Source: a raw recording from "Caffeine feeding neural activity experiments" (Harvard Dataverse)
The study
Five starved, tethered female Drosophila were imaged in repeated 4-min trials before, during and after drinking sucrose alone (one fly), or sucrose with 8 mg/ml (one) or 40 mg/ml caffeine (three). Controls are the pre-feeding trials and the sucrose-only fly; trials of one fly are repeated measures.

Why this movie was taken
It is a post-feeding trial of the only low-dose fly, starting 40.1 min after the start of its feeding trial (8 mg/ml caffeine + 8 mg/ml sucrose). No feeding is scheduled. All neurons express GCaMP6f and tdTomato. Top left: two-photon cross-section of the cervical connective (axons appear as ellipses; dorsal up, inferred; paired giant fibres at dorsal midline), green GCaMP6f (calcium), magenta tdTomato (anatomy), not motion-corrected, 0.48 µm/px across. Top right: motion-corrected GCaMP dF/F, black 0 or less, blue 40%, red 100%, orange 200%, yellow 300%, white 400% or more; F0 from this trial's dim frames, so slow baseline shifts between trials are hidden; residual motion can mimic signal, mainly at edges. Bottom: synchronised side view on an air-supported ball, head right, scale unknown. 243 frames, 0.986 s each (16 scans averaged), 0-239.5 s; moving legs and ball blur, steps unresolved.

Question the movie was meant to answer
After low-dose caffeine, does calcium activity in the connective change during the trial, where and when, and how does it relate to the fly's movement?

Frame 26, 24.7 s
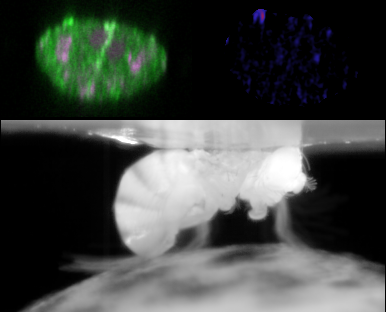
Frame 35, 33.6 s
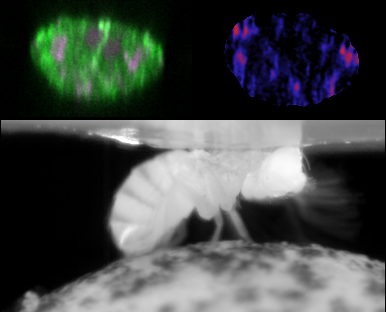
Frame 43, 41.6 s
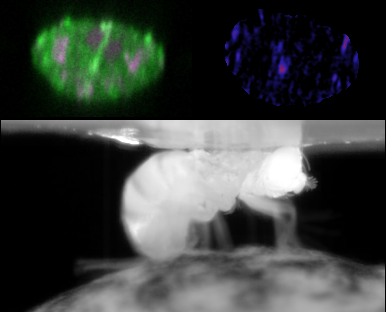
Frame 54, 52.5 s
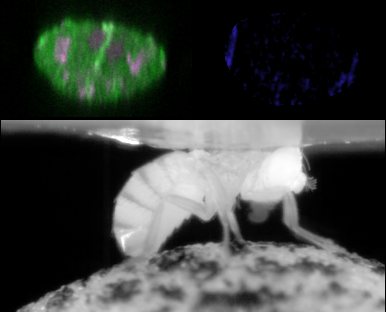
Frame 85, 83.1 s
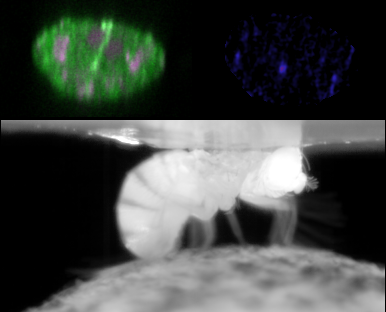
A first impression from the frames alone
A stereotyped state with curled abdomen, extended proboscis and backward hind-leg sweeps, during which the fly moves the ball with a nearly silent connective. Seen: at about 24.7-27.7, 47.5, 61.4, 81.2 and 170.2 s the same combination recurs. The abdomen is curled with its tip near the ball, the proboscis is out, hind legs often trail behind, and the ball smears. Most axons are near baseline, apart from dorsal-midline or dorsal-edge signal. The notes discuss these elements mainly one at a time. Inference: this may be one motor program, such as backward walking or pushing, substrate probing, an egg-laying-like search or a post-meal digestive act, run largely by local nerve cord circuits or a few neck axons. Established: flies can produce leg rhythms within the nerve cord, and egg-laying females bend the abdomen and sample the substrate. The dim F0 may also be drawn from these frames, which would hide tonic activity.

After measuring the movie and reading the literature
Abdomen curled, mouthparts out, walking with quiet neck
In one trial each, two tethered flies (one fed caffeine with sugar, one sugar alone) repeatedly curled the abdomen with the mouthparts out while the ball moved, and most nerve fibres between brain and nerve cord were then much dimmer than in other walking and close to their level at rest, apart from a spot near the dorsal midline.

Ball speed, ball direction and leg kinematics could not be measured, so what this behaviour is, and whether its quiet reflects gentler stepping, stays untested. What follows rests on two flies, one trial each.

When a fly walks on a ball, many axons in its neck light up. This low-caffeine fly also moves the ball another way: the abdomen curls towards the ball, the proboscis is out and the hind legs often sweep far behind. Curl and proboscis coincide in 46 frames against 23 expected from circular shifts; with the hind sweep, all three coincide in 34 against 5. There are seven bouts of four frames or more, one with a slow ball. It is a state but not a rigid one, since the curl also occurs without the proboscis.

The connective is quiet in this state. Mean dF/F is 0.047, against 0.141 in uncurled movement and 0.052 when still. All seven bouts lie below the uncurled-moving mean and six at or below the still mean; the longest is the exception (0.081). About half the state frames are in the F0 pool, but the GCaMP/tdTomato ratio gives a similar picture: 1.10 in the state, 1.08 still, 1.20 walking. The quiet tracks ball contrast, proboscis and curl, and hardly the hind sweep. It begins to set in before the proboscis comes out.

A dorsal-midline patch is spared. It is brighter than at rest, but not clearly brighter than in ordinary walking (p=0.13; sucrose fly p=0.07), and its strongest frames come from one bout. tdTomato rises there too, by 7% (33% in the sucrose fly), so motion contributes.

The sucrose-only fly shows the state in three bouts, all below its uncurled-moving mean but only one at or below its still mean. Caffeine is therefore not needed. The unfed fly counts against generality: it shows one curl bout with hind sweeps, nearly always without the proboscis, and no quieter than its neighbours. The high-caffeine flies were only sampled.

Backward walking, egg-laying-like search and pushing all fit in part. That local nerve-cord circuits run the state is an inference; one-second, section-wide averages cannot exclude a few active or briefly firing axons.

The source paper ties activity to walking in general; I found no mention of this state in the passages read. The nearest work shows MDN axons active in backward walking and dorsal MANs in pushing. What is left as new is the joint posture with a low section-wide signal, in two of three flies scored.

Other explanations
1) Slower or weaker stepping, so less drive, about 0.3. Smear saturates and ball speed is not measured, so the comparison is not speed-matched; compatible with a distinct state.
2) Egg-laying-like substrate search, about 0.25. For: labellum contact, repositioning and ovipositor contact with abdomen bending are published elements. Against: no egg seen, and proboscis contact with the ball not resolved.
3) Pushing or struggling, about 0.25. For: pushing is a known tethered class. Against: the legs are not all extended.
4) Caffeine as necessary cause, about 0.05: full state in the sucrose-only fly. Meal as cause of the full state is not excluded, about 0.2: both flies with it had fed, and the unfed fly lacks the proboscis part.
5) F0 or display artefact for the bulk quiet, under 0.1: the absolute ratio agrees.
6) Position or focus artefact. Curl shifts the section (median 1.8-2.0 px sideways); whole-section tdTomato changes by about 2%, so it does not explain the bulk fall. It may feed the midline spot: tdTomato there rises 7% against GCaMP 22% in the main fly, and 33% against 90% in the sucrose fly, where registration also failed in some frames (shift to 16 px). About 0.25 for the midline signal.
7) Quiet begins before the posture: bout-onset averages are already falling before proboscis onset (main 0.094 to 0.043, sucrose 0.16 to 0.07), so a falling arousal or drive state may come first.

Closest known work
Nearest: PMC6197219 (opened): connective imaging of MDN axons active in brief backward walking and dorsal MANs active when all six legs push down. Same site and preparation family; differs: sparse lines, no curl-plus-proboscis state, no population quiet. Left as new: the joint posture and the low section-wide signal during it.
PMC10076225 (opened, keyword passages): ascending neurons encode walking, resting, proboscis extension; classifies pushing and backward walking. No joint posture in the passages.
PMC9605690 (opened, keyword passages): descending population imaging; backward walking scarce, brief and not analysed.
PMC6549446 (opened, passages): labellum contact, repositioning and ovipositor bending in free egg-laying flies, no neural recording.
PMC6031430 (opened, passages): descending neurons driving abdomen and locomotor behaviours; no connective imaging.
PMC10356611 (abstract only): oviDN calcium in egg-laying decision.
PMC9411199 (opened): source, see above.

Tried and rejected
Missing tests first. Not run: speed-matched comparison and ball direction (not recoverable from 1 s averages; tracking exceeded its range in fast frames and found only shifts of a few pixels in frames 188-192); threshold sweep; hand scoring of the shuffled head crops; bout-level statistics; full scoring of the two high-caffeine movies; equivalence test against still. Came out against: midline more active than in ordinary walking (p=0.13 and 0.07); full repeat in the unfed fly; hind sweep as a predictor of quiet (beta -0.06). Rejected: caffeine as necessary cause (sucrose fly); tonic elevation over still hidden by F0, as far as the display-unit ratio can tell. Axon identity (giant fibre, MDN or MAN) cannot be named. The proboscis box can also catch a foreleg. Boxes differ per movie because flies sit differently. Could processing have made it? One-second averaging hides steps and brief axon events, so short spikes may be missed; section averaging can hide a few active axons; the dF/F was read back from a colour display; co-occurrence within a 1 s bin need not be simultaneous. None of these readily yields the section-wide fall seen in the raw GCaMP panel too.

